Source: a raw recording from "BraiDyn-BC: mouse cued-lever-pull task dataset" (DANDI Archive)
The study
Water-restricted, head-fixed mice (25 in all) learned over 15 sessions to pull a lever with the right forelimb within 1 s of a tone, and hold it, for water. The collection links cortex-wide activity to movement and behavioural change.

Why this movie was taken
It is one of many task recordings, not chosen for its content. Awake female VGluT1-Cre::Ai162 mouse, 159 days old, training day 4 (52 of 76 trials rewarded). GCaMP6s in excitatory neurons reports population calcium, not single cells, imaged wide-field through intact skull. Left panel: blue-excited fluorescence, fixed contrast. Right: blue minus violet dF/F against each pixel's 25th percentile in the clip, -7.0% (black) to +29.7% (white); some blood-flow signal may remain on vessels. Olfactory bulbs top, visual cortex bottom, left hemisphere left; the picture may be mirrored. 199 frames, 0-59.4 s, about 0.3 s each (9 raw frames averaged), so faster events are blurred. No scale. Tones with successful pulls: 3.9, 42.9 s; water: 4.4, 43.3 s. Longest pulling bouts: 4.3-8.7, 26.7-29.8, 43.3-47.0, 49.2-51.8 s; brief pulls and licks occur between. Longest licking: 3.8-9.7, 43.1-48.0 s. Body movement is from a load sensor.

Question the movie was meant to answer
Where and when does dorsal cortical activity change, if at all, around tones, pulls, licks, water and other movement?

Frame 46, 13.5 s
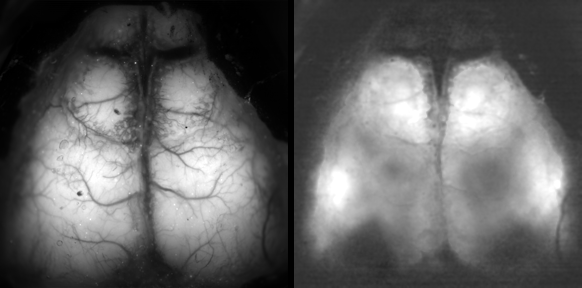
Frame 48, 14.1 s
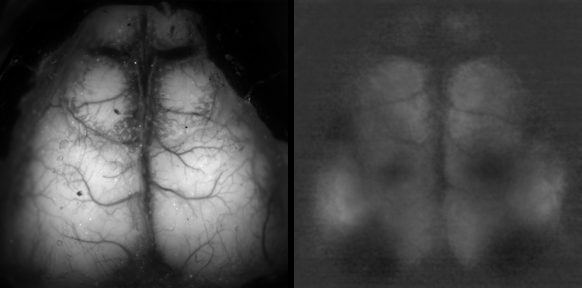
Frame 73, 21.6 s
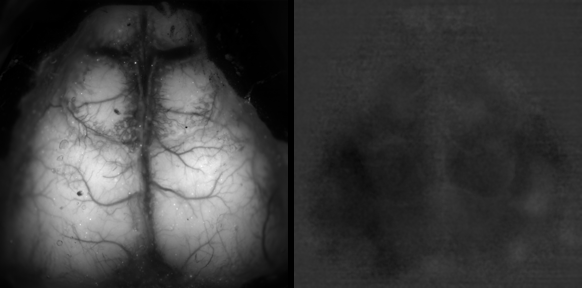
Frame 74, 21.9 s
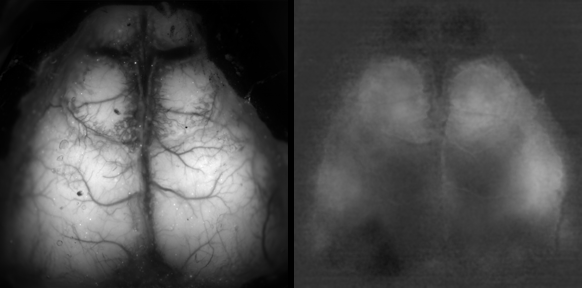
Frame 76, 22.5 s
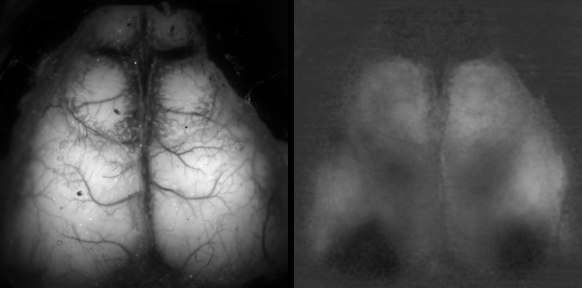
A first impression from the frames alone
Five abrupt frontal-lateral bursts, clustered outside rewarded trials and changing side. Seen: excitatory populations in frontal and lateral cortex jump by up to about 20% or more within about one or two 0.3 s samples at 13.5, 18.3, 22.2, 35.7 and 41.4 s, and largely collapse within 0.6 s. The layout repeats, visual cortex stays out, and the stronger side changes (near equal, equal, right, right, left). None falls in the long pulls or long licking bouts. The event record puts short pulls within about 1 s of four of them. Inference: this could be a whisking, facial or preparation burst that precedes self-initiated pulls, or an epileptiform-like event of the kind reported in some GCaMP6 lines. The side changes argue against one fixed focus, and the sparing of visual cortex argues against a light change. Behavioural meaning and pathology are not mutually exclusive.

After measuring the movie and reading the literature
One mouse shows seizure-like cortical flashes across sessions
One of four mice checked shows sudden, very large, sub-second flashes of activity over much of its cortex in all three of its one-minute clips, resembling (without electrical proof) the seizure-like events known from some calcium-indicator mice, although the dataset's paper says its animals showed no sign of such activity.

What could not be tested comes first: there is no electrical recording, no face video and no full-rate imaging here, so calling these events pathological is an inference.

What is seen: at 13.5, 18.3, 22.2, 35.7 and 41.4 s excitatory activity in frontal motor and lateral somatosensory cortex of both hemispheres jumps within one or two 0.3 s samples, to 16-29% dF/F in the bursts printed, and largely falls back within 0.6-0.9 s, while visual cortex rises by less than 5%. All 5 of 5 reported bursts are real. They are in the raw blue fluorescence, hardly in violet or olfactory bulb, without image shift. Averaging nine raw frames can blunt bursts but not make them.

Are they a class apart? Size alone says no: broad peaks are as tall, and one-frame rise is graded. Size together with brevity says yes: a score needing both a fast rise and a fast fall, with no cut-off, leaves a gap in all three clips of this mouse (12.6 then 6.9; 11.4 then 6.4; 16.5 then 7.6), and three other mice of the genotype never pass 9.9. Narrow peaks above 15% number 5, 11 and 8 in this mouse and 0, 0, 0 in the others; at 10% two of those mice have 3 and 4. So the finding is 24 events, 0.13 Hz, in 1 of 4 mice.

Rate, size and main territory match the interictal-like events of Steinmetz et al., though theirs are nearly always symmetric and these change side. On days 3 and 11 some events recruit visual cortex and 4 of 21 fall within 1 s of a rewarded tone, so the first reader's sparing and outside-trial rules do not generalise.

Behaviour matters somewhat. No onset falls in sustained licking (0 of 26, 5.5 expected). Onsets precede a pull within 1.5 s in 21 of 26 cases versus 15.4 expected (p = 0.016), but not significantly in the main movie, and 26 of 47 pulls have no burst before them. Mouse #54 has weaker fast events of similar layout. An exaggerated normal movement burst therefore stays at about 35%; interictal-like discharge at about 60%.

The source paper says its animals showed no such activity; its Fig. S2 was not available. What remains new is one candidate case in a VGluT1-Cre::Ai162 animal that seems at odds with that statement; the Ai162 founding paper could not be opened. No claim is made for the other 21 mice.

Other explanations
1. Normal whisk, twitch or preparatory activity, unusually strong in this mouse: about 35%. FOR: mouse #54 shows 10-15% fast events with a similar layout (frontal plus lateral/posterior, limb cortex dark); pooled, 21 of 26 onsets precede a pull within 1.5 s versus 15.4 expected outside long bouts (p = 0.016), 17 of 26 within 1 s versus 11.2 (p = 0.015), 13 of 26 within 0.6 s versus 7.5 (p = 0.015). AGAINST: lags spread 0-3.2 s; only 21 of 47 pulls preceded; no single clip significant at the 1 or 1.5 s window; the other three mice also pull but lack events of this size. A discharge that triggers movement would give the same link, so it does not separate the two.
2. Light, motion, haemodynamic, display or averaging artefact: <3%. See a check. Averaging nine raw frames can only lengthen and lower a burst, not create one; it does hide true duration. The percentile baseline shifts offsets, not one-frame jumps.
3. Arousal or state-dependent synchrony: about 3%; no pupil data here.

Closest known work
PMC5604087 (Steinmetz et al. 2017, opened) is nearest: interictal-like events in GCaMP6 lines, judged by prominence versus width, antero-lateral, usually weak in visual cortex, nearly always symmetric, no obvious behaviour. Same: size, isolation by size plus brevity, rate, main territory. Differs: mainly Emx1-Cre;Ai93; Slc17a7-Cre;Camk2a-tTA;Ai93 1/5, Slc17a7-Cre;Ai95 0/7; Ai162 not in their Table 2; here side and territory vary and there is no LFP. Left as new: a candidate case in one VGluT1-Cre::Ai162 mouse.
PMC12307678 (source, opened): reports absence.
PMC6086366 (Daigle et al. 2018, Ai162, cited by the source on this point): could not be opened; a prior Ai162 report is not excluded.
PMC9671502 (Mitelut et al. 2022, passages opened): slow multi-second activity before self-initiated pulls, unlike sub-second bursts.
PMC5196025 (whisker motor cortex and movement initiation; abstract opening only): supports the movement rival.

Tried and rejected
Light, motion, violet and display causes. Absolute dF/F scale as the reason for the mouse difference. Width cut-off creating the cluster: dropped the cut and the gap remained with rise-and-fall sharpness, though not with rise alone. Circular-shift pull test (p = 0.0006) set aside as too generous; stricter null p about 0.015, per clip mostly not significant (only day 3 at 0.6 s, p = 0.044; a check, uncorrected for three windows). Visual sparing and timing outside trials as general rules rejected. Mouse #54 has one event near threshold (36.3 s, 14.8%). Event counts depend on the measure in GC#122: 24 narrow >15% peaks, 26 rise onsets, 27 by sharpness. Searches for Ai162 epileptiform reports gave only Steinmetz. Limits: one minute per session, one session per control mouse, clips cut around task events.

